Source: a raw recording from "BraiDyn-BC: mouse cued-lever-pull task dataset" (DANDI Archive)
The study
The database links wide-field calcium imaging of the mouse dorsal cortex to behaviour while 25 mice learn, over 15 sessions, to pull a lever after a tone for water. The same mice were also imaged at rest and, after training, under anaesthesia during sensory stimulation.

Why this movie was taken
It is one of the anaesthetised sensory sessions, collected to record sensory-evoked cortical activity; the excerpt was not chosen for its content and may be uneventful. Head-fixed female, VGluT1-Cre::Ai162, 217 days old; GCaMP6s in excitatory neurons, imaged through the intact skull, reports population activity, not single cells. Left panel: blue-excited fluorescence, fixed contrast. Right panel: blue minus violet dF/F, brighter = more active, from -3.4% to +21.3% against each pixel's 25th percentile in this clip; some blood-flow signal may remain on vessels. Olfactory bulbs at top, visual cortex at bottom, left hemisphere on the left. 199 frames, 0-59.4 s, about 0.3 s apart, each averaging 9 raw frames. Stimuli: flashing light to the left eye 3.9-4.9 and 33.6-34.6 s; white noise 13.5-14.5 and 44.2-45.2 s; right whisker pad stimulation 23.0-24.0 and 53.5-54.5 s. No behavioural video; spatial scale not recorded.

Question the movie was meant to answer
Does cortical activity change around each stimulus, where and when, and what does it do between stimuli?

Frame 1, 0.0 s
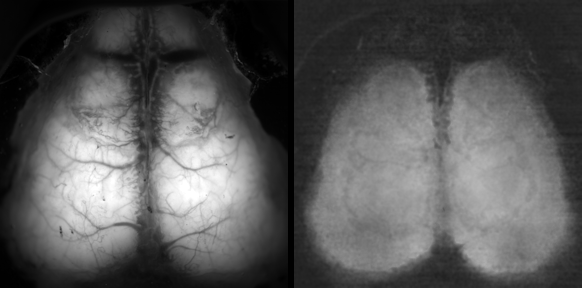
The excitatory neurons of the mouse dorsal cortex are being watched as a population: both hemispheres lie behind the olfactory bulbs, with frontal and motor areas anteriorly, somatosensory cortex in the middle and laterally, and visual cortex at the back. When these neurons fire, calcium enters and GCaMP6s brightens, decaying over roughly a second or more, so each pixel sums the recent activity of many cell bodies and their processes. Sensory pathways to cortex mostly cross, so the left-eye flash should favour right visual cortex and the right whisker stimulus left barrel cortex; auditory cortex lies far lateral, probably at or beyond the visible edge. The experiment asks whether such inputs still reach cortex under anaesthesia, which in other work often sets neurons into slow, synchronous alternation between active and silent states.

No stimulus has yet come, but the cortex is already active. Calcium signal is moderately raised above the low reference level across nearly all of both hemispheres, slightly stronger in right medial-posterior cortex and weaker in a left posterior patch, while the bulbs and midline sinus stay low. This breadth and bilateral symmetry suggest a spontaneous, shared active state, though one frame cannot show whether it is rising or fading.

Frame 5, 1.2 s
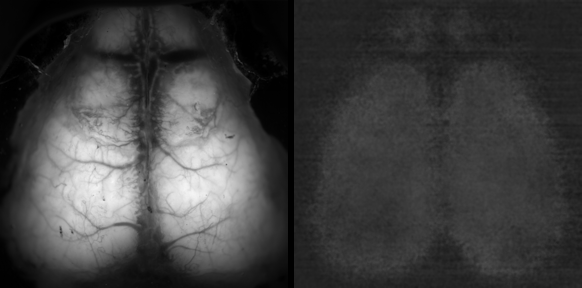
The excitatory population has fallen silent together: the shared active state seen at the start was already ending, and within 1.2 s calcium drops close to the low reference level across both hemispheres. The right medial-posterior cortex, strongest at first, loses its lead by 0.3 s while frontal areas still hold their signal. The steepest fall follows between 0.3 and 0.9 s, nearly in step everywhere, and then slows. Only a faint, patchy remainder is left.

A fall this fast and this widespread fits most neurons stopping firing at about the same time, with the sub-second decline then set largely by calcium clearance and GCaMP6s unbinding, so spiking probably ended before the signal did. Under anaesthesia, such a stop is typical of an active-to-silent transition, when recurrent excitation collapses across connected cortex. No stimulus has been given, so this is spontaneous. The olfactory bulbs do not share the drop and rise very slightly, too weakly to interpret.

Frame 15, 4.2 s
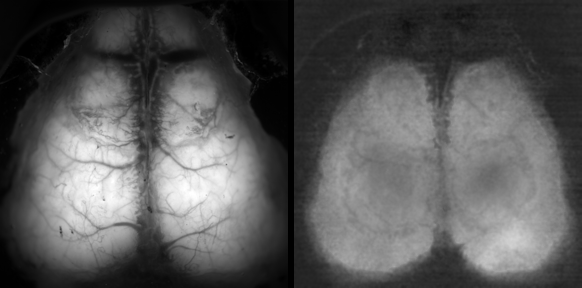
The excitatory population stays silent until about 3.0 s, with calcium across both hemispheres sinking below its reference level, and then re-enters an active state as a travelling wave. Right visual cortex ignites first, at 3.3 s, rising about 5% against 2% on the left, while frontal and lateral cortex remain dark. By 3.6 s left visual cortex has joined and activity runs forward along the medial strip (probably retrosplenial to medial frontal cortex); by 4.2 s nearly all dorsal cortex is active, with a weaker patch in each central, probably somatosensory, region.

The wave is visible about 0.6 s before the listed left-eye flash at 3.9 s. If that time is exact, the wave began spontaneously; but it starts in the visual cortex opposite the stimulated eye, so a flash that really came earlier than listed could also explain it. Recurrent excitation probably recruits neighbouring cortex, with callosal and medial long-range connections helping it spread. Right visual cortex is now brightest, in a more focal spot than before. Contralateral flash input may be adding to the wave there, but this site also led it, so the two cannot yet be separated.

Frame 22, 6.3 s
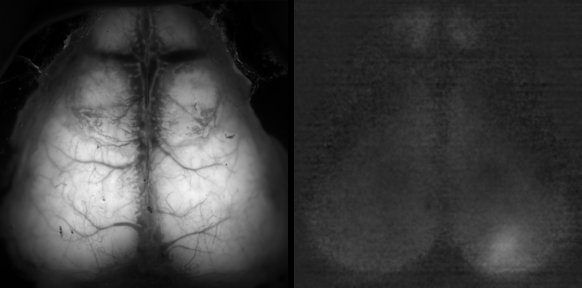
The excitatory population ends its shared active state, but right visual cortex stays active longer than the rest. Most of the cortex holds or slightly strengthens its calcium signal until 4.8-5.1 s, when the right visual focus peaks near 19%, then falls steeply by 5.4 s and nearly reaches reference by 6.3 s. Frontal and lateral areas fade ahead of the medial strip, so the silence, like the wave, is not perfectly simultaneous.

The remaining focus sharpens as its surroundings fall silent: right visual cortex exceeds left by 4% at 4.2 s and 9% at 5.4 s, then fades after the flash ends at 4.9 s. Left visual cortex has no counterpart. This favours a contralateral, thalamus-driven flash response on top of the wave, with slow GCaMP6s decay prolonging it. In another anaesthetised mouse of this dataset, right visual cortex likewise outlasts left late after each left-eye flash. Extra local firing where the wave began remains possible; the second flash can test this.

The olfactory bulbs climb through the end of the active state to about 3% at 6.0 s, later than cortex; delayed bulb firing or residual blood-flow signal could explain it.

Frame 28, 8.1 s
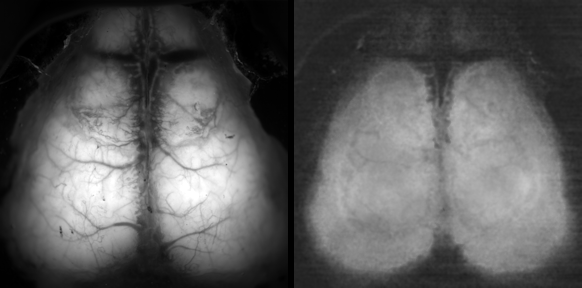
The excitatory population starts a second back-to-front wave, this time with no stimulus. As the right visual focus fades, lateral and frontal cortex sink below reference, so the silence is at its deepest just before the wave. Left visual cortex ignites at 6.9 s, and both visual cortices are active by 7.2 s. Activity then runs forward, ahead along the medial strip at 7.5 s, and sweeps nearly all dorsal cortex by 7.8 s. The central somatosensory patches fill last, and by 8.1 s a spot in right lateral somatosensory cortex is brightest.

Two waves 3.6 s apart, starting on opposite sides, suggest that posterior cortex is most ready to restart recurrent firing. Right visual cortex may have lagged because its recent activity left it less excitable. Here the leading visual areas do not stay brightest, which strengthens the flash-response reading of the earlier right focus.

The olfactory bulbs dim until about 7.5 s, then brighten again to about 2% by 8.1 s, following the cortex with a delay of a few tenths of a second; the cause is unresolved.

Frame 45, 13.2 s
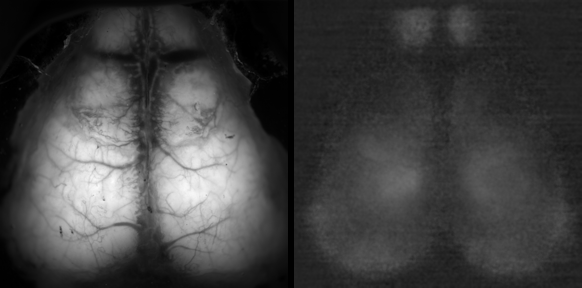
The excitatory population completes a third spontaneous wave, stronger than the second. Activity from the second wave is only partly fading at 9.0 s, lingering in frontal-lateral and left visual cortex. By 9.6 s both medial visual areas are rising together, and by 9.9 s activity runs forward along the medial strip while somatosensory cortex stays low. By 10.8 s both hemispheres are active, and calcium peaks around 11.4 s, near 16% on average. Repeated posterior starts about 3 s apart fit recurrent excitation restarting after a recovery period.

The posterior medial strip, probably retrosplenial, is already relatively weak at 10.8 s, as if early-recruited neurons stop early. Frontal cortex then fades ahead of somatosensory cortex. At 13.2 s a left medial somatosensory or parietal focus has stopped falling while the rest of cortex still declines, so local firing is probably restarting there rather than merely outlasting its surroundings. This precedes the noise listed at 13.5 s, though only by one frame.

The olfactory bulbs brighten with this wave to about 7%, peaking at or just after the cortical peak, and fade more slowly than cortex.

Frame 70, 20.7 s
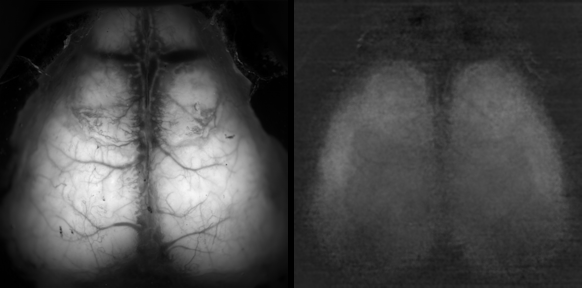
The excitatory population enters a fourth cortex-wide active state at the noise, stays silent unusually long, then reactivates without a stimulus. At 13.5 s both medial parietal areas rise together while visual cortex still falls; medial and lateral areas follow, and by 14.4 s both hemispheres are active, with weaker patches in visual cortex. The left parietal rise had begun one frame earlier, and the previous rhythm also predicts a state here, so noise may have advanced it but is not shown to have triggered it. Faint far-lateral spots on both sides, near auditory cortex, were largely left over from the previous state.

Calcium is near reference by 15.9 s and deepest at 18.6 s. This state was weaker than the third wave, yet its silence is about twice as long, so the strength of the preceding activity alone does not set the pause. At 18.9 s the right hemisphere restarts first, in medial frontal and lateral somatosensory cortex, with visual cortex last; by 19.5 s activity is bilateral. At 20.7 s visual cortex has faded most, while frontal and lateral cortex, especially left lateral somatosensory, remain active.

The olfactory bulbs sink slowly below reference during the silence and recover little in the new state.

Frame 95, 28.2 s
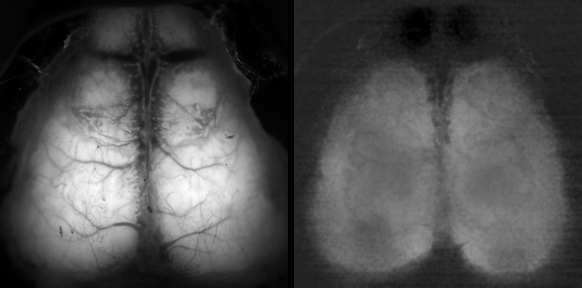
The excitatory population passes through two more shared active states, the first coinciding with the right-whisker stimulus. Visual cortex is silent by 21.9 s, with only faint frontal-lateral activity left. At 22.5 s lateral somatosensory and frontal cortex of both hemispheres rise almost together, visual cortex least, and calcium peaks at 23.1 s. The rise is visible about 0.5 s before the listed whisker onset at 23.0 s, so the state began spontaneously or the listed time is late.

From 23.1 to 24.9 s a compact left lateral somatosensory focus, at the expected place of barrel cortex, exceeds its right counterpart by 1-2% and outlasts its surroundings. This one-sided focus fits a crossed whisker response on top of the shared state, although one trial cannot exclude local spontaneous firing.

Calcium then sinks to its lowest at about 27.3 s. Activity returns without a stimulus, first in medial frontal cortex on both sides at 27.6 s; by 28.2 s it is brightest in posterior medial cortex and weaker in central somatosensory patches. The start is therefore frontal, unlike the earlier waves from visual cortex. The states before and after the whisker pause differ little in strength, so their unequal silences are unexplained. The olfactory bulbs fall with cortex but stay low when it reactivates.

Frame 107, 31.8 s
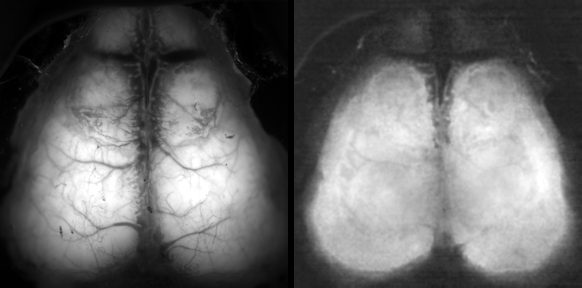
The excitatory population completes one short active state and builds a stronger one, both without a stimulus. By 28.8 s the central somatosensory patches have caught up, but a core of visual cortex, clearest on the left, stays weak. Calcium falls by 29.4 s and is low at 30.0 s, leaving only a faint central remnant.

The next wave begins by 30.3 s, again from back to front: both visual cortices and then the medial strip rise while frontal-lateral cortex is still falling. Nearly all dorsal cortex is active by 31.2 s and brighter still at 31.8 s, with right lateral somatosensory cortex among the strongest. The pause is far shorter than the one before this pair, although the state preceding it was somewhat stronger, so activity-dependent adaptation alone does not explain the timing. Visual cortex, weakly recruited in the first state, was perhaps left more excitable to help lead the second.

The olfactory bulbs climb slowly from their trough through both cycles, so their signal smooths over the individual cortical states.

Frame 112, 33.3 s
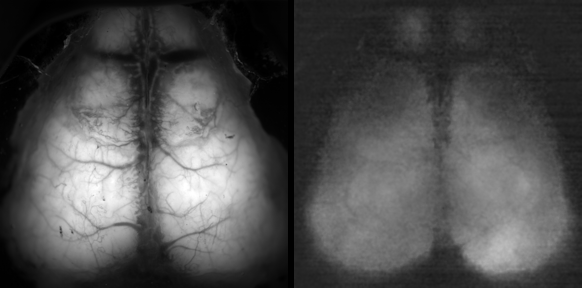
The excitatory population ends its strong active state from front to back, but right visual cortex stays active. Calcium is highest across most of cortex around 32.1 s, near 16% on average. At 32.4 s frontal cortex is already fading, while central somatosensory-parietal cortex, especially on the right, still brightens. Everything then falls steeply, with recurrent firing probably failing first in frontal areas.

By 33.0 s a focus emerges in right visual cortex, and at 33.3 s it exceeds the left by about 6% as the rest dims. It resembles the focus around the first flash, yet precedes the listed 33.6 s onset. Spontaneous local firing could explain it, but right visual cortex also led by about 0.6 s around the first flash, so in this clip the stimulus times may be listed late by roughly that much. In another anaesthetised mouse of this dataset, right visual cortex rises 0.2-0.3 s after the listed flash, so such an offset would not be general.

The olfactory bulbs hold their level as cortex quiets, higher on the left.

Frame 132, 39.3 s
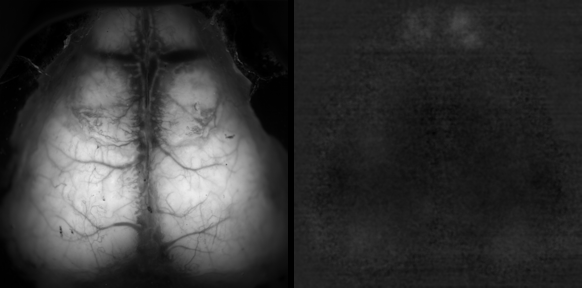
The excitatory population launches two back-to-front waves, then falls into a deep silence. At the listed flash onset the right visual focus is fading while left visual cortex begins to rise; by 33.9 s left visual cortex leads, and by 34.2 s both are strongly active, with activity running forward medially while frontal-lateral cortex stays low. By 35.4 s frontal cortex has joined but posterior activity is fading, most slowly in right visual cortex, which exceeds the left by up to 7% at 35.1 s. A second wave without a stimulus starts in left visual cortex at 36.0 s and spreads widely by 37.2 s.

The late right focus peaks about 1.5 s after the listed onset, as around the first flash. This repetition makes a crossed flash response likely, with a prolonged or delayed component. The left lead does not fit purely crossed input; it could reflect callosal recruitment, light reaching the other eye or a spontaneous wave. A left visual focus is still visible at 37.2 s, over 2 s after the flash, so a lasting focus by itself is not proof.

By 39.3 s most cortex is below reference. The bulbs stay raised through both waves and fade later.

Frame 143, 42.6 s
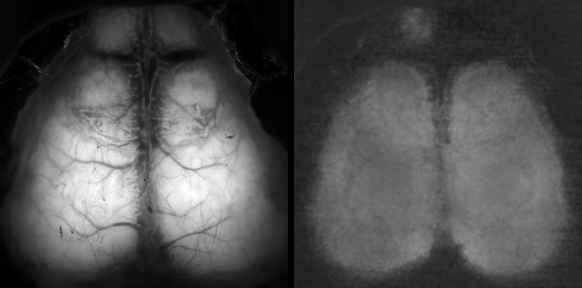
The excitatory population rests in a long, deep silence and then reactivates almost everywhere at once, without a stimulus. Calcium keeps sinking in both hemispheres until about 41.7 s, well after most firing must have stopped. Slow GCaMP6s decay probably explains much of this, with residual blood-flow signal possibly deepening the trough. Two closely spaced waves came just before, but an earlier close pair was followed by a short pause, so accumulated adaptation alone does not predict this length.

At 42.0 s the right hemisphere begins to recover first, with faint rises of 1-2% in medial, probably parietal, somatosensory and medial frontal cortex, while most of the left, both visual cortices and the far lateral edges remain silent. By 42.6 s both hemispheres are active from frontal to visual cortex, with left central somatosensory cortex slightly weaker. Like the restarts after the two earlier long silences, this one lies forward of visual cortex. Recruitment this fast and even suggests that rested neurons across the cortex had regained excitability together.

The bulbs fade to reference by 40.5 s; from 42.3 s only the left brightens, as the cortex reactivates.

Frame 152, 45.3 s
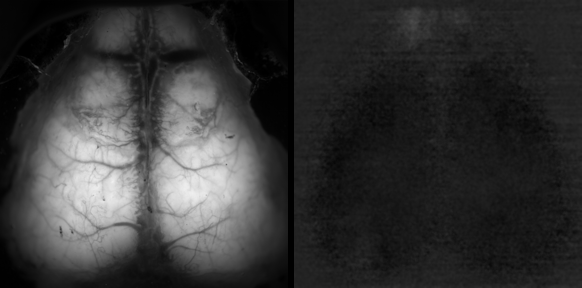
The excitatory population turns its near-simultaneous reactivation into a brief, moderate active state, then falls silent and stays so through the second noise. Calcium peaks around 42.9-43.2 s, strongest in right central somatosensory-parietal and lateral cortex, where recovery began, while visual cortex, especially the left, takes less part. By 43.5 s all areas are falling. Frontal and lateral cortex empty ahead of the central areas, so firing probably fails there first again.

The noise starts at 44.2 s, when calcium is already almost at reference, and by 45.3 s the signal has sunk below it with no new wave or lateral focus. The first noise coincided with a new cortex-wide state, so this failure weakens the idea that sound triggered it. However, this noise arrived only about 1 s after a peak, when cortex may be hard to recruit again, and any auditory response may lie beyond the visible edge.

The bulbs, mainly the left, stay raised while cortex silences, then fade.

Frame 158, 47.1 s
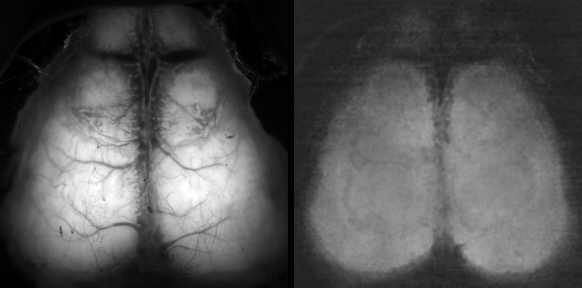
The excitatory population reaches its deepest silence since the last active state, then restarts in a back-to-front wave without a stimulus. Calcium keeps sinking in both hemispheres until about 46.2 s. By 46.5 s both visual cortices rise together, the left slightly more, while frontal and lateral cortex stay below reference. By 46.8 s activity has run forward along the medial strip of both hemispheres almost equally, with frontal-lateral cortex lagging; by 47.1 s nearly all dorsal cortex is active, almost evenly.

The restart comes about 1.3 s after the noise ends and begins in visual cortex, so a direct sound response is unlikely. Visual cortex took less part in the preceding state, and its lead again fits the idea that less recently active neurons recover excitability sooner. Recurrent and long-range excitation then probably recruits the rest within about 0.6 s, with callosal coupling helping keep the hemispheres nearly in step.

The left bulb stays faintly raised through the silence and dims as the wave spreads.

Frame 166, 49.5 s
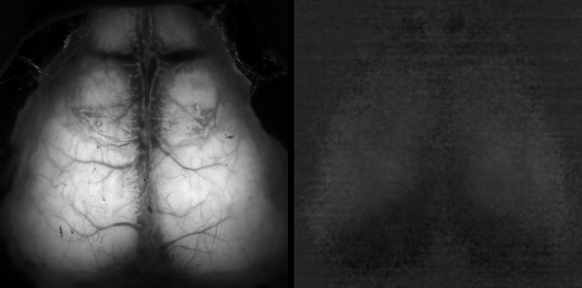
The excitatory population ends its active state from back to front, in roughly the order it was recruited. By 47.4 s calcium has risen further over most of cortex, but visual cortex is already slightly weaker. By 48.0 s visual cortex and the posterior medial strip, probably retrosplenial, have dropped steeply, while frontal, somatosensory and especially far-lateral cortex are still strongly active. The remaining areas then decline together, leaving only faint central-lateral signal at 49.5 s, when visual cortex is below reference.

The boundary between quiet and active cortex is fairly sharp, nearly mirrored across hemispheres and almost stationary as the signal fades. This suggests that visual-retrosplenial areas shut down as a linked network, rather than silence creeping evenly forward. Early-recruited neurons probably accumulate adaptation first, as proposed for the third wave. Frontal firing does not fail first here, so the front-to-back endings seen earlier are not a rule.

The olfactory bulbs, faintly raised until about 48.3 s, sink below reference by 49.5 s.

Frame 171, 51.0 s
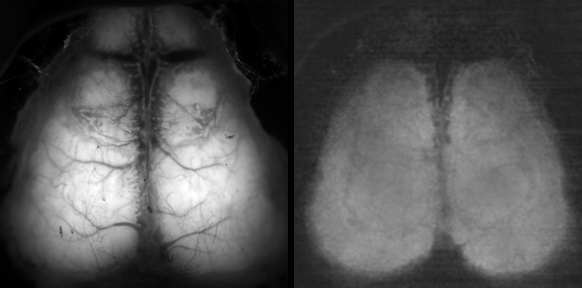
The excitatory population launches another back-to-front wave without a stimulus, and the areas that fell silent first restart first. The central-lateral remnant of the last state fades until about 50.1 s, when both hemispheres are almost uniformly silent. Left visual cortex clearly ignites at 50.4 s, with the right barely rising and frontal-lateral cortex still below reference. By 50.7 s both visual cortices are strongly active, and activity runs forward along the medial strip and the posterior-lateral margin, skirting central somatosensory cortex. By 51.0 s nearly all dorsal cortex is active, with a slightly weaker central patch, clearest on the right.

Visual cortex had quieted by 48.0 s, so its neurons had over 2 s to shed adaptation, whereas central cells fired longest and are recruited last. This order supports local recovery as one cause of the posterior lead. The right side's roughly 0.3 s lag fits callosal recruitment, although a shared thalamic drive is possible.

The olfactory bulbs stay near or below reference, not joining the wave.

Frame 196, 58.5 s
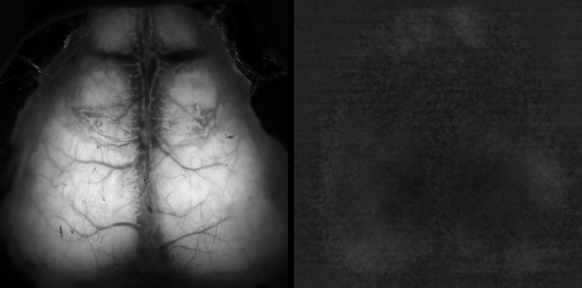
The excitatory population passes through closely spaced active states, one around the second whisker stimulus, then falls silent. By 52.2 s visual and retrosplenial cortex, especially on the right, have quieted while far-lateral somatosensory cortex is intensely active on both sides, more on the right. Before the rest is silent, left lateral somatosensory cortex reignites first at 53.1 s, rising about 4%, with frontal areas close behind and visual cortex last; at 53.4 s it is brightest and posterior medial cortex has joined. By 54.6 s little but a faint left lateral remnant stands out.

This reversal from right to left dominance recurs at the site favoured around the first whisker stimulus, which makes a crossed whisker response probable. The rise is visible about 0.4 s before the listed 53.5 s onset, so a timing offset or a coincident spontaneous state must still be excluded.

Both visual cortices start another wave at 55.2 s without a stimulus, and right lateral cortex is brightest by 56.1 s. Left visual cortex brightens again at 56.7-57.0 s while posterior medial cortex fails first; lateral and left visual areas persist at 57.3 s. By 58.5 s nearly all cortex is silent.

The bulbs peak at 54.0 and about 57.0 s, roughly 0.6 s after the cortical peaks, and dim between.

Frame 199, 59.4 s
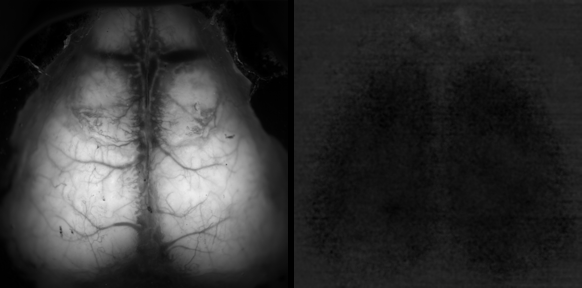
The excitatory population sinks into a shared silence, and the clip ends before it restarts. The last traces of the preceding state, in right lateral somatosensory and left visual cortex, fade by about 59.1 s. Posterior medial cortex, which failed first, starts lowest, but frontal and lateral cortex catch up, so by 59.4 s both hemispheres lie almost evenly below reference and are still falling. The signal has not reached the depth of the earlier long silences, so the length and depth of this one stay unknown. Most firing had probably stopped already; slow calcium and GCaMP6s decay, perhaps with residual blood-flow signal, would carry the signal down.

The bulbs dim slightly, leaving a faint signal mainly on the right.

Over the whole clip, spontaneous active-silent cycling dominates. Crossed flash and whisker responses are both probable, the flash one more strongly, but they begin before the listed times; a sound response is not shown.

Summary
Excitatory neurons of the dorsal cortex behave as one loosely coupled excitable network under anaesthesia. Recurrent, long-range and callosal excitation probably ignites shared active states; what ends them is not shown. GCaMP6s outlasts the spiking, and residual blood-flow signal may deepen the troughs.

Both hemispheres, already active at 0 s, fall silent after 1.2 s. Waves then repeat, often only a few seconds apart. Many start in visual cortex, run forward along the medial strip and fill central somatosensory cortex late (from 3.3, 6.9, 9.6, 30.3, 36.0, 46.5, 50.4 and 55.2 s). Others start in parietal cortex (13.2-13.5 s), in frontal and lateral cortex (18.9, 22.5, 27.6 s), in the right hemisphere in front of visual cortex (42.0 s) or in left barrel cortex (53.1 s). Endings also vary, front first near 32.4 s but back first near 48.0 s. The longest silences, with troughs near 18.6, 27.3 and 41.7 s, follow moderate states, whereas the strongest states (11.4, 32.1 s) are followed by restarts within about 2 s.

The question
The movie answers this partly. Between stimuli, cortex cycles spontaneously between shared activity and silence, and this is clear. A crossed flash response is probable: right visual cortex exceeds left by 7-9% about 1.5 s after each listed flash (5.4, 35.1 s), and its largest excesses in the clip all fall around the two flashes. Another anaesthetised mouse of the dataset shows a similar late right excess. A crossed whisker response is also probable but weaker: left barrel cortex exceeds right by 1-2% around both whisker stimuli (23.1-24.9, 53.1-54.6 s) and rarely elsewhere. However, right visual cortex rises about 0.6 s before the listed flashes and the whisker-linked states 0.4-0.5 s before the listed onsets, so chance or a timing offset must be resolved. Noise gives no consistent response: a state starts at 13.2-13.5 s, silence holds at 45.3 s. Two trials per stimulus cannot average out the rhythm.

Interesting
1. Restart site may depend on the length of the silence. After the three longest silences activity returned in front of visual cortex (18.9, 27.6, 42.0 s), whereas many shorter pauses ended in visual cortex, including where it had quieted first (48.0, then 50.4 s). Confidence is low to moderate. Test: map origin against silent time over many cycles, then silence visual cortex optogenetically.

2. The pause is not longer after stronger activity. Over 14 states, higher peaks were followed by shorter gaps. In anaesthetised rats, active and following silent durations correlate weakly and positively, as fluctuations plus adaptation predict (PMC5582872). Confidence is low, because few cycles were sampled and stimuli may have cut some pauses short. Stimuli could also trigger states: in isoflurane-anaesthetised mice sound evokes bursts even in visual cortex (PMC3504086). Test: long stimulus-free recordings, then stimuli at chosen phases with sham trials and logged onset pulses.

3. The olfactory bulbs partly follow cortex with a delay of about 0.3-0.6 s, so they can look bright as cortex quiets (6.0, 54.0 s); slow drifts and one-sided rises (42.3 s) add to this. One of two other anaesthetised mice shows a similar lag. Delayed bulb activity or residual blood-flow signal could explain it. Confidence is moderate for the lag, low for the cause. Test: record respiration and bulb electrical activity, and examine the violet channel alone.

